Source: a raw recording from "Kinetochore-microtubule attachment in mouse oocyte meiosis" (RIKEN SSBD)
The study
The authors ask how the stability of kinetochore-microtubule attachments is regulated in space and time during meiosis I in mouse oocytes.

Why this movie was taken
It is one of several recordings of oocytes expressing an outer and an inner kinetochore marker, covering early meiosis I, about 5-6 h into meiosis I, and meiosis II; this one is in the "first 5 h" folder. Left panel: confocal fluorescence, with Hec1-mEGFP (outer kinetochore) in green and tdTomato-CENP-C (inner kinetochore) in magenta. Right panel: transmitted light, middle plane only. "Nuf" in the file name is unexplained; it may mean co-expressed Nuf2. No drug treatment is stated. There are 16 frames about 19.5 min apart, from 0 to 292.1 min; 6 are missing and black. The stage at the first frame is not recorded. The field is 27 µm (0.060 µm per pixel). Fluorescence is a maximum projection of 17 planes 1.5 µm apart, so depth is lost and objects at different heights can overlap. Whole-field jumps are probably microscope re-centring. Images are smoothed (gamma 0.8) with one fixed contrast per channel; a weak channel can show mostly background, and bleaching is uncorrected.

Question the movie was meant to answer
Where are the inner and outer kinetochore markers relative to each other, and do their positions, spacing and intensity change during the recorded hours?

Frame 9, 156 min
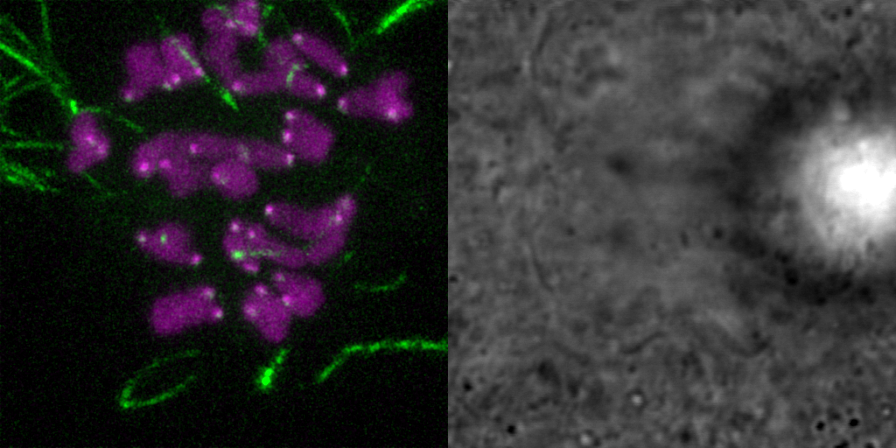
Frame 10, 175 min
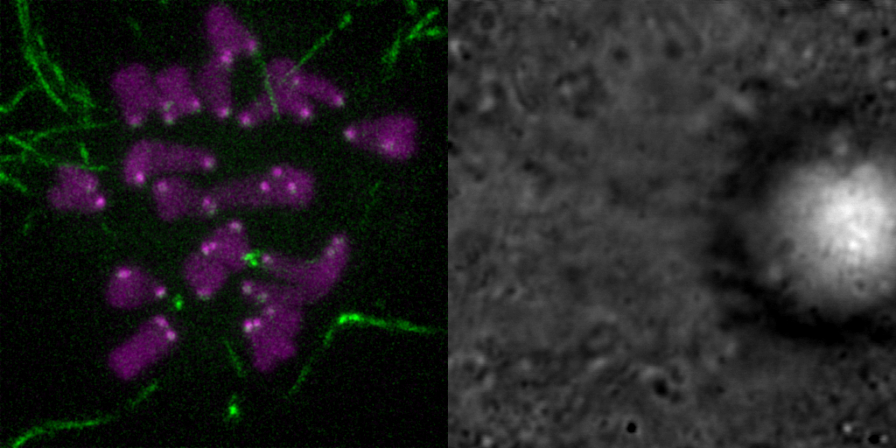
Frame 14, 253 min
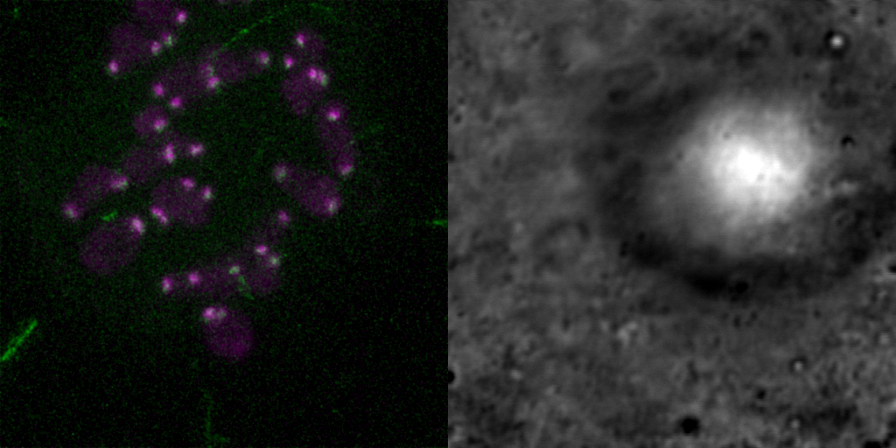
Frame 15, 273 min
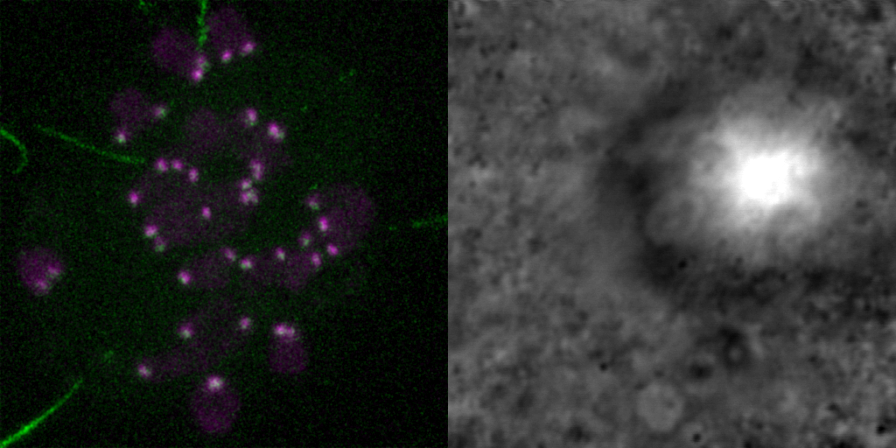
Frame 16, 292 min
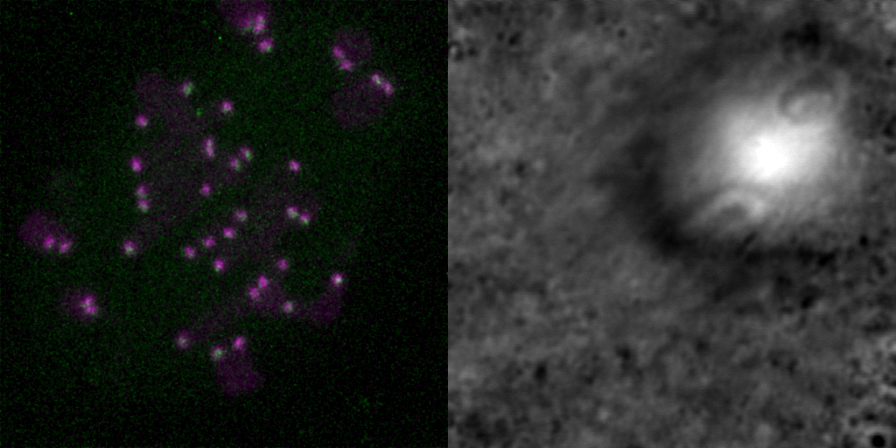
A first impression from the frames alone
The CENP-C arm coat is lost while centromeric CENP-C holds up. Seen: arms are strongly coated at 97-175 min and dim at 253-292 min, while centromeric spots still stand out. Bleaching alone should dim both compartments. Inference: arm-bound CENP-C is a weak, exchangeable pool that is released or moved to centromeres during prometaphase. Most of the late drop falls in the unseen interval between 175 and 253 min, during which the chromosomes also form the ring, so the two may be linked.

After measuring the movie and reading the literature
Arm-bound CENP-C fades faster than centromere CENP-C
In 3 of 4 filmed mouse egg cells, an introduced fluorescent centromere protein (CENP-C) coated whole chromosomes early on and then faded about eight- to ninefold from the arms over a few hours while the centromere spots changed little; the fourth cell lost only about half of its coat.

The mechanism is untested and the source paper was not available; what follows is a well-supported description with an inferred cause.

CENP-C is an inner kinetochore protein that should mark centromeres. Before nuclear envelope breakdown the main oocyte shows bright centromere clusters and faint haze. By 78 min tagged CENP-C outlines whole bivalents; the coat peaks at 97 min, then fades.

The fading is selective. Arms fall from 0.419 to 0.051 between 97 and 292 min, whereas spot height above local surroundings goes from 0.375 to 0.362. Pasted test spots are recovered nearly correctly on bright arms, but the earliest frames are noisy. Choosing only separate bivalent-sized objects gives the same answer: late arms are dimmer than every early object in 9 of 9, 6 of 6 and 9 of 9 late object-frames in three oocytes, and 12 of 13 in L18. Spots in those objects are less steady than the field average, down to 0.67x in the main movie, so retention is approximate.

By oocyte, 4 of 4 lose arm signal faster than centromere signal, but the strong loss (to 0.11-0.12x) is in 3 of 4. L18 stops at 0.48x, its spots are near noise, and its bivalents remain compact and partly clumped. Expression, health and stage cannot be separated in one cell.

Could the data processing have made this? These are maximum projections, smoothed, with gamma and one fixed contrast. Overlap exaggerates early arm brightness somewhat, and bivalent area shrinks, but isolated objects still lose arm signal, and gamma variants leave a four- to ninefold loss in the three strong cases. Missing frames hide part of the main movie; L25 and L19 fill those hours and decline smoothly.

Bleaching is an unlikely sole cause. In L13 both compartments fade with a steady ratio of 0.116-0.126. That control is one late oocyte; from frame 10 onward the fall is to about 0.7x, and the steadiness depends on the documented gamma.

The first reader was right about differential loss but not its timing: about 69% comes before 175 min. Exchange, release and movement to centromeres are not shown; per-object spots do not rise in the main movie or L25.

The simplest reading is that excess expressed CENP-C sticks weakly to chromatin when the nucleus opens and is lost as the free pool dilutes, degrades or changes affinity. Mitotic holding of CENP-C at centromeres is known in chicken cells (PMC8942963). The nearest oocyte papers, in the passages read, report only kinetochore signal (PMC13679647, PMC7253481). New, as far as found, is the arm-versus-centromere time course in four oocytes. Practically, early tdTomato-CENP-C intensity needs local background subtraction.

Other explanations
1. Bleaching alone: about 3%. L13 keeps its ratio and the long-movie centromeres change far less than arms. A stage-specific difference in replenishment could still affect centromere steadiness.
2. Degradation or dilution of a free pool in equilibrium with the arms: about 35% as mechanism; indistinguishable here from release, since cytoplasmic background is near zero throughout.
3. Cell-cycle (CDK1-linked) retargeting from general chromatin to CENP-A: about 25% as mechanism. Rising CDK1 is stated in PMC12214816 and CENP-C immobility depending on the CENP-A-binding motif and CDK1 site in PMC8942963; untested here.
4. Transfer of arm protein to centromeres: about 10%. Whole-field centromeres rise in L25 and L19 (1.24x, 1.35x) but not in main (0.97x), and per-object spots give 0.92-0.95x in main and L25.
5. Link to ring formation or bivalent stretching: about 10%. No step in L25 or L19. L18, which keeps its coat, has compact, partly clumped bivalents: one case, also explicable by higher expression or poor health.
6. Overlap in projection: minor. Separate objects show the same loss, though their projected area also shrinks (main 2947 to 2214 pixels; L19 about 2500 to 1783), so orientation or thinning may contribute some.
7. Gamma, saturation or spot-picking bias: not enough to make the effect.

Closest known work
Nearest in system: PMC13679647 (passages opened): mouse oocytes with mNeonGreen-CENP-C mRNA, imaged live; kinetochore localisation measured. No arm coat or its loss in the passages read. 
Nearest in process: PMC8942963 (passages opened): chicken DT40 FRAP; CENP-C mobile in interphase, less mobile in mitosis, dependent on its CENP-A-binding motif and a CDK1 site. Same: centromeric CENP-C is held in M phase. Differs: somatic cells, endogenous tag, no arm pool in the passages read. 
PMC7253481 (passages opened): same tdTomato-CENP-C construct name and lab, mouse oocytes; used as kinetochore marker; no arm coat in passages read. 
PMC10721191 (passages opened): Drosophila oocytes; CENP-C dynamic in prophase; excess CID spreads over chromatin and recruits CENP-C. Differs in stage and driver. 
PMC12214816 (passages opened) and PMC7363986 (passages opened): background only. PMC4696500 not opened. 
Left as new: the time course of arm versus centromere signal for a tagged CENP-C after envelope breakdown, in 4 oocytes.

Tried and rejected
First spot detector counted arm noise (233 'spots' in main f6); replaced by top-30 spots with inverted-image null, injection and per-object spots. Exponential-plus-plateau fits not used: the main plateau is negative. Rejected: bleaching, saturation or gamma as sole cause; the claim that most loss is in the unseen interval. MII_L6 f13 failed segmentation, so that movie is not used quantitatively. Per-object analysis found no usable object in main f6 and f14, L25 f4 and f11-13, L19 f12-13, L18 f5-7, so the early peak is not covered by it. Searches ran out before CENP-C binding to general chromatin could be searched.

